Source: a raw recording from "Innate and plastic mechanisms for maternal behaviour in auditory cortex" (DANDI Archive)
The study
Pups away from the nest emit ultrasonic distress calls, and virgin female mice can learn to retrieve them while co-housed with a mother and litter. The authors imaged calcium in excitatory or inhibitory neurons of female auditory cortex during pure tones, recorded pup calls and tempo-morphed calls, to ask how much call sensitivity is innate and how experience and oxytocin shape it.

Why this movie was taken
Mouse NV119 (C57BL/6) is a pup-naive virgin never co-housed with pups, a control for hearing calls under the microscope on three consecutive days; this is day 2. Calls with changed inter-syllable intervals were played. The session label includes 71b, listed as a prototypical call; the numbers after it may code the morphs, but this is not stated. Sound times are not stored. In vivo two-photon imaging of excitatory neurons, one grey panel; a cell brightens as calcium rises with firing. The indicator is not named. About 3.9 frames/s; raw frames 847-1080 of 1620, clip 0-58.62 s. A 5-frame (1.3 s) running mean and slight smoothing blur fast changes; grain is photon noise. Fixed contrast; no motion or bleaching correction. Scale and orientation unknown.

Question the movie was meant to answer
Which cells, if any, change brightness during the recording, when and how often, and do they change together or separately?

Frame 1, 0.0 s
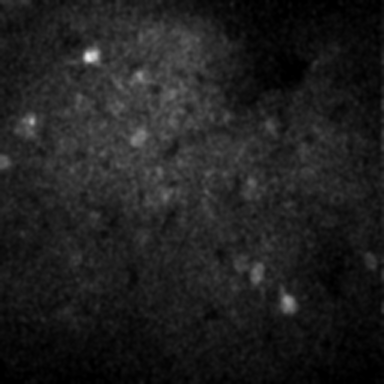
Excitatory neurons of auditory cortex receive sound-driven input from thalamus and from each other. When one fires, voltage-gated channels admit calcium, which binds the indicator and brightens the soma; pumps and buffers then clear it, usually over about a second or longer, so this signal reports bursts better than single spikes. The fine glow between somata is neuropil, the mixed dendrites and axons of many labelled cells. This virgin has never lived with pups, so pup calls with altered syllable spacing test what her cortex responds to without maternal co-housing, though she also heard calls the day before.

At this moment only about ten somata stand clear of the neuropil, a sparse pattern typical of upper cortical layers. One compact soma is by far the brightest, and another bright one extends a short process, probably a proximal dendrite. Several others, including an oval cell in the close-up, glow moderately and fairly evenly. A single frame cannot separate recent firing from high resting calcium, heavy indicator expression or a nucleus filled with indicator, as in some overexpressing cells. Small dark gaps are probably unlabelled cells or capillaries, and the large dark zone probably lies under a surface vessel. Only rises and decays will identify active cells.

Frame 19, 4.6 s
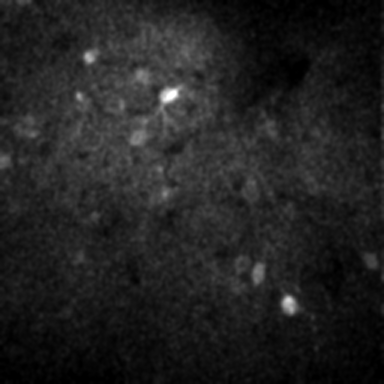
A previously inconspicuous neuron has probably just fired a strong burst: between 3.8 and 4.6 s its soma rises from near neuropil level to the brightest in the field, and thin processes below it, probably proximal dendrites, become visible. Back-propagating spikes can open calcium channels along dendrites, which would light soma and branches together. A small spot at a faint cell to its left also brightens, but most somata do not. The dark gaps in the surrounding neuropil keep their pattern, so a change of imaged depth is unlikely to explain so large a rise.

Other neurons have already been active on their own schedules. The left-hand cell peaks around 0.8-1.5 s, then fades, as calcium clearance after firing would produce. The right-edge neuron peaks near 3 s. The lowest bright soma climbs in two steps, at the start and again to about 4 s, and is already dimming as the new neuron lights. The initially brightest soma dims more gradually, so part of its opening brightness was probably transient. Without sound times, none of this can be called call-evoked.

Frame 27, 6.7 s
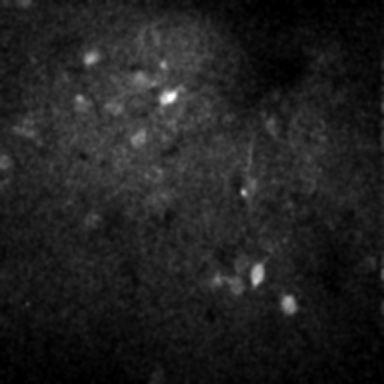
Activity spreads beyond one neuron. The burster brightens with its branching dendrites to about 5.4 s, and during the same second the neuropil glow rises by about a seventh across much of the field, then falls again by 6.7 s. Neuropil pools signals from axons and dendrites of many cells (PMC5519560), so this probably reports a brief rise in shared input or network activity, although the cortex also moves sideways by under a tenth of a soma width. The steady soma near the burster hardly changes, which argues against a simple brightness artefact.

In the lower cluster, a faint cell and its connecting process follow the burster by about half a second, peaking near 5.5 s. The neighbouring oval soma rises later, to a peak at about 6.7 s. These separate peaks suggest different neurons firing in turn within one loose episode.

The burster's partial fall fits calcium clearance overtaking entry, with the running mean stretching its timing. A thin process and a spot that appear beside a mid-field cell may be active fibres or may have been carried into the plane. The upper-left soma declines slowly throughout.

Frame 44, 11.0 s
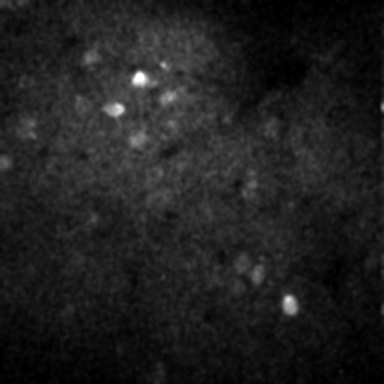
Three excitatory neurons begin to fire almost together as the burster recovers. The burster's soma first brightens again to a second peak at about 8.2-8.7 s, roughly 3 s after the first, then fades to moderate brightness by 11.0 s. Renewed firing would explain this, with clearance winning once spiking stopped.

From about 10 s, the neuron just above and to its left, the one farther left and the distant lowest soma all start to rise within a few tenths of a second. The first climbs fastest and is near its peak by 10.8 s, while the other two are still climbing at 11.0 s. The lowest soma had dimmed until about 9.2 s, so this is a fresh rise. A soma between the upper pair and the mid-field cell stays nearly steady and the neuropil pattern holds, so a focus shift is unlikely. Near-coincident onsets could reflect shared sound-driven or local input, but also chance, and the averaging makes their order uncertain.

Meanwhile the oval soma decays over several seconds, as clearance would produce, and the upper-left soma dims before recovering slightly. The mid-field process and spot are lost, through decay or a small movement.

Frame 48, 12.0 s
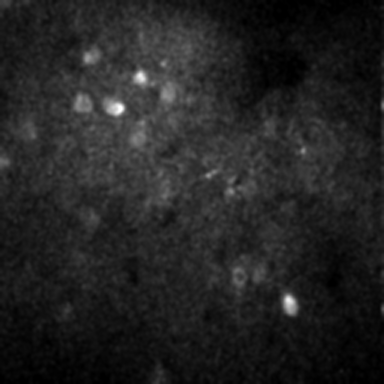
The cortex is both moving and becoming more active. From about 11.5 s the neuropil glow climbs across most of the field, and the left neuron of the upper group, faint until now, brightens steadily into a ring, the pattern of cytosolic indicator excluded from the nucleus. A diffuse rise with several cells joining suggests that many processes are receiving input together.

Tissue motion accounts for some new outlines. In the lower cluster, a ring-shaped soma emerges by 12.0 s between two faint disc-like cells that lose definition, a short process and spots appear across mid-field, and the burster becomes broader as the tissue starts to slip sideways. Firing alone would not redraw a cell's outline, but averaging could spread a quick shift over these frames.

The neuron above and left of the burster fades from about 11.5 s, consistent with calcium clearance after its recent burst. Its left-hand neighbour, which now shows a dim shoulder, and the lowest soma stay bright, having peaked about half a second later.

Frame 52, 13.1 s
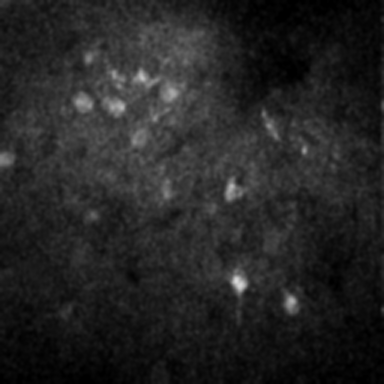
A loose wave of activity peaks across the tissue. The neuropil reaches its highest level, about a sixth above its earlier value, at 12.5-12.8 s, and the ring-shaped neuron in the lower cluster fires with it: between 12.0 and 12.8 s its dim rim and dark nucleus give way to a bright, filled soma with a thin process below, probably a dendrite. The mid-field cell rises within a fraction of a second of it, although new structure appears there too. The burster and the left neuron of the upper group also gain modestly.

Movement contributes, because the tissue slips sideways by about a tenth of a soma width and returns during the same second. Leaving the nucleus for the cytoplasm around the dendrite's base would fill a ring, so the exact size of each rise is uncertain. Focus alone is less likely to lift the neuropil throughout the field while the steady soma stays level.

Not every cell joins. The lowest bright soma dims, and the left-hand neighbour fades to match its shoulder, which may be a second cell. Beaded processes now flank the neuron above and left of the burster, and a separate one appears beside the dark zone by 13.1 s.

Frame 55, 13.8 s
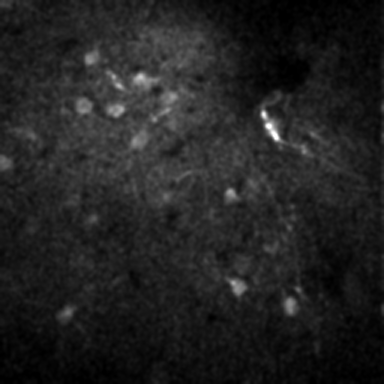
A bright beaded segment beside the dark zone lights up steeply from about 13.2 s and becomes the brightest structure in view, joining thin fibres at both ends. It could be a dendrite, a varicose axon or part of a soma. Within about 0.3 s of it, a lower-left soma far across the field also begins to rise from near background, so the two may share input or may both have entered the plane.

Fine processes sharpen in the same interval: an arc at mid-field, beaded threads toward the lower cluster, and branches around the segment. They could be axons and dendrites carrying the preceding activity, but thin fibres are very sensitive to small depth changes. The neuropil pattern here resembles neither earlier frames nor itself a second before, so the plane is probably settling at a slightly different depth.

Meanwhile calcium is being cleared elsewhere. The neuropil glow falls, the lower-cluster neuron dims and loses its lower process while gaining an upper-left corner, the mid-field cell shrinks, and the left neuron of the upper group dims back toward a ring. Their fading fits clearance, but the changed outlines also point to movement.

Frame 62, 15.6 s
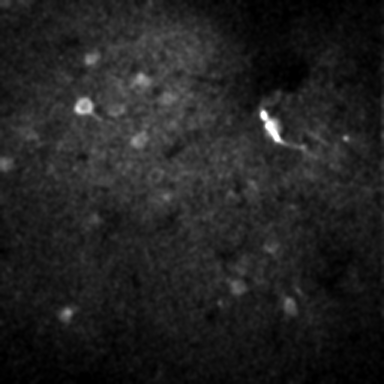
A neuron at the left of the upper group has probably just fired a burst. Its soma is dim until about 15.1 s, then brightens steeply to a strong ring by 15.6 s, and a thin process, perhaps a proximal dendrite or axon, lights up beside it. The nucleus stays darker, as expected if the indicator is mostly cytosolic. Neighbouring somata barely change over the last half second, so a plane shift is a weaker explanation here. The neuron immediately to its right had already faded, so the two do not rise together.

The preceding wave is now being cleared. From 13.8 s the lower-cluster neuron loses about half its signal in under 2 s and the fine processes fade, as expected after firing stops, while the mid-field cell is lost sooner and may have left the plane.

Two signals keep rising first. The lower-left soma peaks at about 14.6 s and then decays in place, and the beaded segment broadens and saturates the display, near its maximum by 15.4 s. The soma's peak and decay favour firing over a cell simply arriving in focus. A spot to the segment's right is probably an active process or one crossing the plane.

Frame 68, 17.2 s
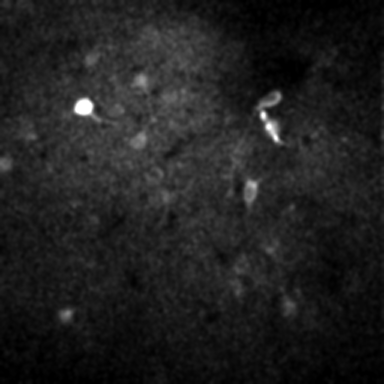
The burst in the left neuron of the upper group continues, with calcium entering faster than it is cleared. Its ring fills until the whole soma saturates the display by about 16.4 s and stays there to 17.2 s, so any later peak or early decay is hidden, as is the darker nucleus. Its thin process stays lit and the soma barely moves. Nearby somata stay level or dim slightly.

On the other side of the field, two more neurons begin to fire together. From about 16.8 s a mid-field neuron emerges as a tapered soma with a brighter rim, and a hollow body above the beaded segment brightens with it, both still rising at 17.2 s. The lower-left soma turns upward at about the same time. The neuropil pattern between these cells does not change, so firing explains their joint rise better than a move in depth.

Before that upturn the beaded segment and its right-hand fibre dim together, as clearance would produce, and the lower cluster continues to fade. The hollow body probably is a soma with a dark nucleus. It appears to meet the segment's upper end, but overlap could mimic a connection.

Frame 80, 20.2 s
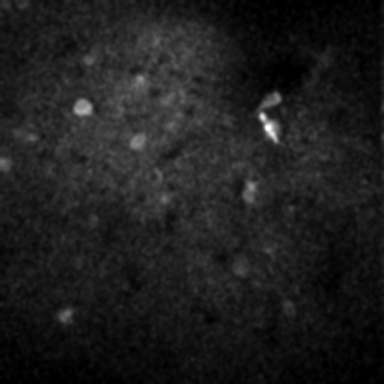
Four signals peak within about a second, then several neurons recover together. The mid-field neuron, the hollow body and the distant lower-left soma peak at about 17.7-17.9 s, and the beaded segment, rising again from 17.2 s, peaks at about 18.5 s. This is a near-coincident event rather than a solitary burst, and could reflect shared input or chance.

The left neuron of the upper group, already saturated, leaves saturation between 17.7 and 18.2 s, falls quickly to about 19.2 s, then declines more slowly and is still brighter than before the burst. That tail may reflect slow clearance or indicator unbinding, or some continued firing. Its soma keeps its position and round outline, which supports clearance over focus loss, although its process, nearly gone by 18.7 s, could have left the plane.

The mid-field neuron and hollow body also fade smoothly over seconds, as pumps and buffers remove calcium faster than it enters. As the hollow body dims its interior looks less distinct, and the mid-field cell loses some of its tapered shape. Two small spots brighten near the steady soma around 18.7-19.2 s and vanish by 20.2 s. They could be local calcium signals or processes crossing the plane. The lower cluster continues its decay, leaving one faint disc.

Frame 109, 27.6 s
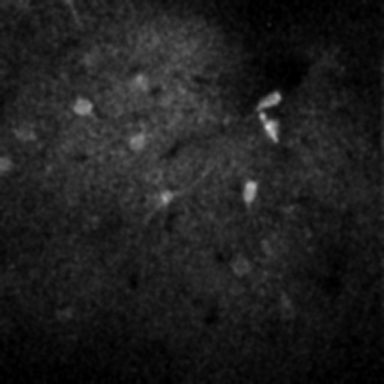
Different excitatory neurons fire in turn. The beaded segment goes first, brightening with its right-hand fibre from about 20.5 s and saturating by 22 s. The neuron below it, the tapered cell that emerged at 16.6 s, then fires a strong burst: its soma is dim at 21.5 s, bright with thin processes at both ends by 22.8 s, and saturated by 24.1 s. It then declines steadily to 27.6 s in place, with a time constant of about 3.5 s, as calcium clearance and slow indicator unbinding would produce.

The left neuron of the upper group brightens again, more weakly, as a ring at 24.1-25.1 s, so its earlier tail was not the end of its activity. It starts later than the burst below the segment and overlaps its decay, while most somata do not join.

The hollow body dims until about 25.6 s, then more than doubles to a peak near 27.1 s while the adjoining segment keeps fading. Their opposite changes weaken the idea that they are one cell, and favour renewed firing in the hollow body. The lower-left soma decays to near background after a small rise near 24 s. By 27.6 s a small mid-field soma and its long processes have begun to brighten.

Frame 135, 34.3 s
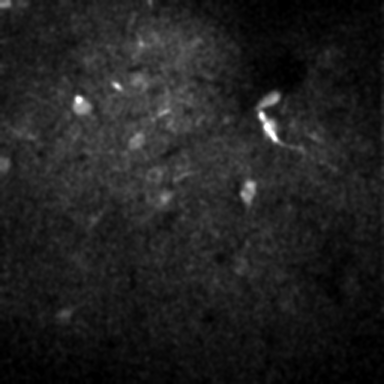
Excitatory neurons keep firing in turn. The small mid-field soma brightens with its processes to a peak near 28.9 s, then decays in place over about 4 s, as a burst followed by calcium clearance would. Its long process is lost sooner. The left neuron of the upper group follows, saturating by 29.9 s and declining through 32.0 s. The hollow body peaks near 32.0 s while the beaded segment keeps dimming, further evidence that they are separate cells.

From about 32.5 s several signals rise close together. The left neuron gains a bright cap and a smaller fourth rise, the neuron below the segment brightens to about 33.8 s, and short processes light around the upper group. The segment then surges with its right-hand fibre from about 33.8 s, and the lower-left soma starts up some 0.3 s later. Segment and lower-left soma also rose together near 13.5 and 17.5 s, so they may share input.

Focus is a weak explanation for the surge. The hollow body touching the segment and the small mid-field soma go on decaying smoothly, the steady soma hardly changes, and the neuropil pattern holds. Slight movement may still affect the thinnest processes and outlines.

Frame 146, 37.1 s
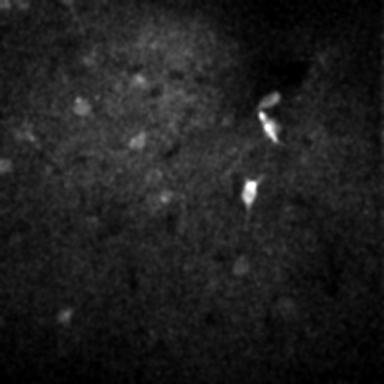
The neuron below the beaded segment has probably fired another strong burst. Its soma dims and loses its two-lobed outline by 35.8-36.1 s, then brightens steeply from 36.6 to 37.1 s, as processes at its upper and lower ends light up. The same pair accompanied its burst near 22.8 s, so these are probably its proximal dendrites, filling with calcium or simply becoming visible as the cell brightens. Neighbouring somata barely change over that last second, which favours firing over focus and shows no sign of a shared response.

Before it, the beaded segment and the lower-left soma complete their shared rise, peaking within a few tenths of a second of each other at about 35.3-35.6 s. Both then decline in place, and the segment's right-hand fibre disappears as it narrows, consistent with calcium clearance. The left neuron of the upper group loses its cap and also decays.

The short processes of the upper group and mid-field vanish over the same seconds, through clearance or slight movement. The hollow body fades slowly throughout.

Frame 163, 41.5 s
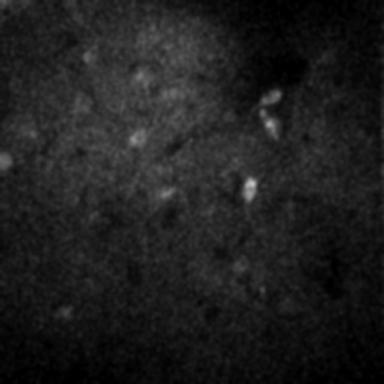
The neuron below the beaded segment finishes its second strong burst and clears calcium. Its soma saturates at about 37.9 s, falls fastest until 39.9 s, then declines more slowly and is still bright at 41.5 s. Its two processes disappear by about 39.4 s while the soma keeps its place and outline, so early dimming probably reflects pumps and buffers overtaking calcium entry. No neighbouring soma shows a comparable rise, so this event again looks largely solitary.

The other active cells continue earlier recoveries. The left neuron of the upper group returns to neuropil level, the lower-left soma fades, and the beaded segment dims smoothly until its separate beads show, all before or without an abrupt change.

From about 40 s tissue motion contributes more. The cortex slips by roughly a seventh of a soma width and the neuropil pattern changes, a faint mid-field ring is lost, the small soma below it becomes a slanted streak, and a dark cleft lengthens nearby, probably a capillary entering the plane. The upper-left and left-edge cells brighten slightly from 41 s, which could be firing or the new plane.

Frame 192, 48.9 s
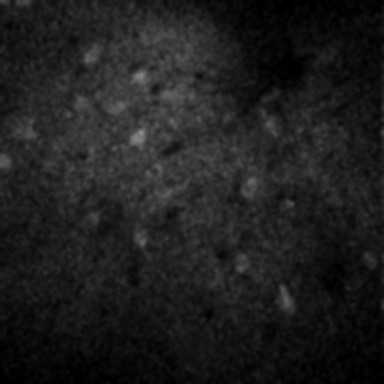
The neuron below the beaded segment completes its long recovery, with no new burst evident. Its soma dims through 46.3 s, then appears as a faint ring by 47.6-48.9 s, consistent with calcium returning toward baseline in cytoplasm around an indicator-poor nucleus. The hollow body fades faster than after its earlier peaks in the first seconds, so the new plane may cut into it, while the segment declines slowly apart from a small rise near 44.5 s.

Two neurons of the upper group become moderately active. The upper-left soma brightens to about 44 s, sinks by 45.6 s, then gains slightly again near 47.6 s, a rise and fall that fits weak firing although it starts as the plane settles. The neuron between it and the steady soma is near neuropil level at 41.5 s, a dim ring by 45.1 s and brightest at 47.6 s. Its return to faint by 48.9 s is quick for calcium clearance, so focus may shorten it. The steady soma below changes little.

The lower-left soma is at background by about 43.5 s. The lowest soma, bright in the first seconds, re-emerges in tapered form, and faint somata appear at lower mid-field and the right edge by 48.9 s.

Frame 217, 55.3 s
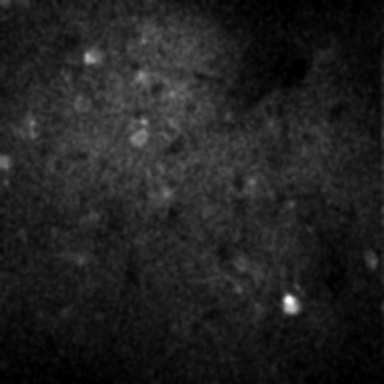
Four excitatory neurons probably become active at different times. The right-edge neuron and the lowest, tapered soma rise together from about 50.5 s. The right-edge cell gives a clear transient, peaking near 51.5 s, falling by 53 s and recovering briefly near 54 s. The lowest soma first rounds up by 50.9 s, then brightens strongly to 52.7 s, holds a plateau, and steps up again to its maximum at about 55 s. The early change of shape may mean that the plane moved from its dendrite toward the cell body, but the later steps, with little change in outline, fit calcium entry and repeated firing.

A small spot in a far-left cell follows about a second later, bright at 52.2-53.2 s, weaker at 54.3 s and mostly gone by 55.3 s, as clearance would produce. It may be part of the soma or a process. A neuron at the upper left then brightens between 54.8 and 55.3 s, too late to judge its decay.

Most other somata do not join. A mid-field ring and a second disc in the lower cluster come and go only faintly, and the neuropil pattern does not change, so there is little sign of further movement in depth.

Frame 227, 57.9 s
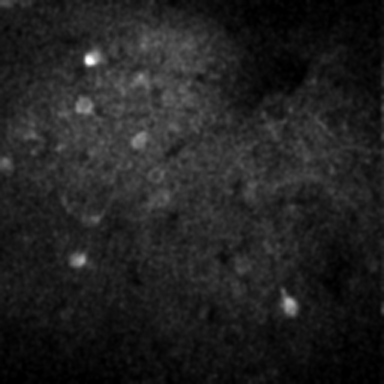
Several neurons fire in quick succession while the neuropil brightens. The upper-left neuron leads: its soma keeps brightening from 55.3 s and saturates in part by about 56.6 s. A lower-left soma nearer the field centre than the earlier one, and so probably another cell, rises steeply from 56.1 to 57.1 s. The left neuron of the upper group reappears as a ring from about 56.4 s and peaks near 57.6 s, at the site of its earlier bursts. The neuropil glow rises by about a tenth, greatest near 56.5 s, which suggests that many processes are active together.

The three somata stay in place and the neuropil pattern holds, so firing is the likelier cause, although the tissue slips slightly sideways and the fainter changes could come from movement. The steady soma becomes tapered and loses the spot above it, and fine fibres and a mid-field ring appear faintly.

Other cells clear calcium meanwhile. The right-edge neuron fades, and the lowest soma dims while a process reappears at its upper end. The upper-left neuron is only slightly dimmer by 57.9 s, so clearance has barely begun to win there.

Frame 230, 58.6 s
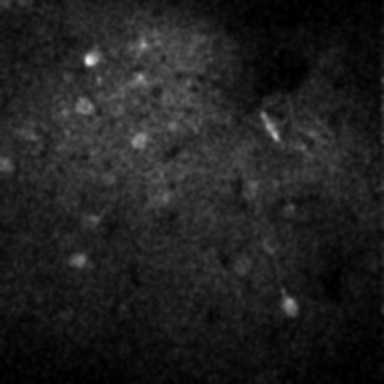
The beaded segment beside the dark zone begins a new rise as most other active cells recover. It brightens steeply from about 58.1 s as a thin streak, much as it looked at the start of its first rise near 13.1 s. Renewed calcium entry is plausible, and a small shift bringing its brightest process into the plane could add to it, but the clip ends before a peak or decay can decide.

Elsewhere calcium is being cleared. The upper-left neuron, the lower-left soma, the left neuron of the upper group and the lowest soma all dim in place within the same second, and the neuropil glow falls. A spot sharpens above the upper group, and the lowest soma's process can be traced farther upward, perhaps through slight movement.

Across the clip, the most convincing bursts came from individual neurons, some repeatedly, but they were not always separate: a few rose within a second of one another, and at about 5.4, 12.8 and 56.5 s the neuropil brightened with them. Without sound times, none can be tied to pup calls.

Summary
Excitatory neurons of auditory cortex admit calcium when they fire, and pumps and buffers then clear it, so a bright soma reports recent bursting. In this pup-naive virgin, about fifteen neurons showed rises of about a second followed by decays over roughly 2-7 s. An upper-group neuron peaked around 5.5 s and 8.5 s. The left neuron of that group surged at 16.4 s, more weakly at 24-25 s, again at 29.9 s, and modestly near 33 and 57.5 s. The neuron below the beaded segment burst at about 24 s and 38 s, with smaller rises near 17.8 and 33.8 s. The hollow body peaked near 18, 27 and 32 s, and the beaded segment near 15.5, 18.5, 22 and 35.3 s. The upper-left neuron, bright at the start, rose weakly near 44 s and strongly from 55 s.

The neuropil also brightened across much of the field at about 5.4, 12.8 and 56.5 s, by roughly 9-16%. The tissue slipped by up to a sixth of a soma width, and its fine pattern changed at about 13.5 s and again at 40-41 s. Elsewhere the plane held well enough that most somatic rises are probably activity.

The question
The movie answers this partly. Many neurons change, mostly at different times, and several do so repeatedly. Some rises come close together: three neurons start within a few tenths of a second near 10 s, four signals peak within about a second near 18 s, and the upper-left, lower-left and left upper neurons follow one another at 55-57.5 s. Across all active cells, however, onsets were no more synchronous than their own time-shifted records. The exception was the beaded segment with the earlier lower-left soma, which rose together near 13.5, 17.5 and 34 s. That pair was picked out afterwards, one of its rises came with a plane change, and it was only weakly linked in another recording that day, so the link is tentative.

Exact counts and onsets remain uncertain because of motion, saturation and the 1.3 s averaging. Weak responses may be missed. Without sound times, the movie cannot show call responses, morph preference or any effect of inexperience.

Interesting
1. Bursts fade exponentially over seconds. This could mean sustained firing that tapers, or short bursts reported by a slow indicator. I am fairly confident of the events, but not of their cause. Sound-aligned trials, faster unaveraged imaging and targeted cell-attached recording would separate these.

2. The beaded segment and hollow body touch yet peak at different times, so I am fairly confident that they are separate cells. The segment may be a bright dendrite or varicose axon overlying a soma. In another recording of this field that day, both brighten and decay repeatedly. A depth stack with sparse structural labelling could trace both.

3. The neuropil rises at 5.4 and 12.8 s came with small sideways slips. In awake mice, running goes with depolarization of auditory cortex (PMC5883328), and whisking twitches modulate some of its neurons and can themselves be sound-evoked (PMC13326863). These episodes may therefore follow movement or arousal as well as sound. This is speculative, as neither wakefulness nor movement is documented here. Motion in depth matters less for somata than for thin processes (PMC7318612), but recording body movement and pupil size, and comparing sound with silence, would test it.

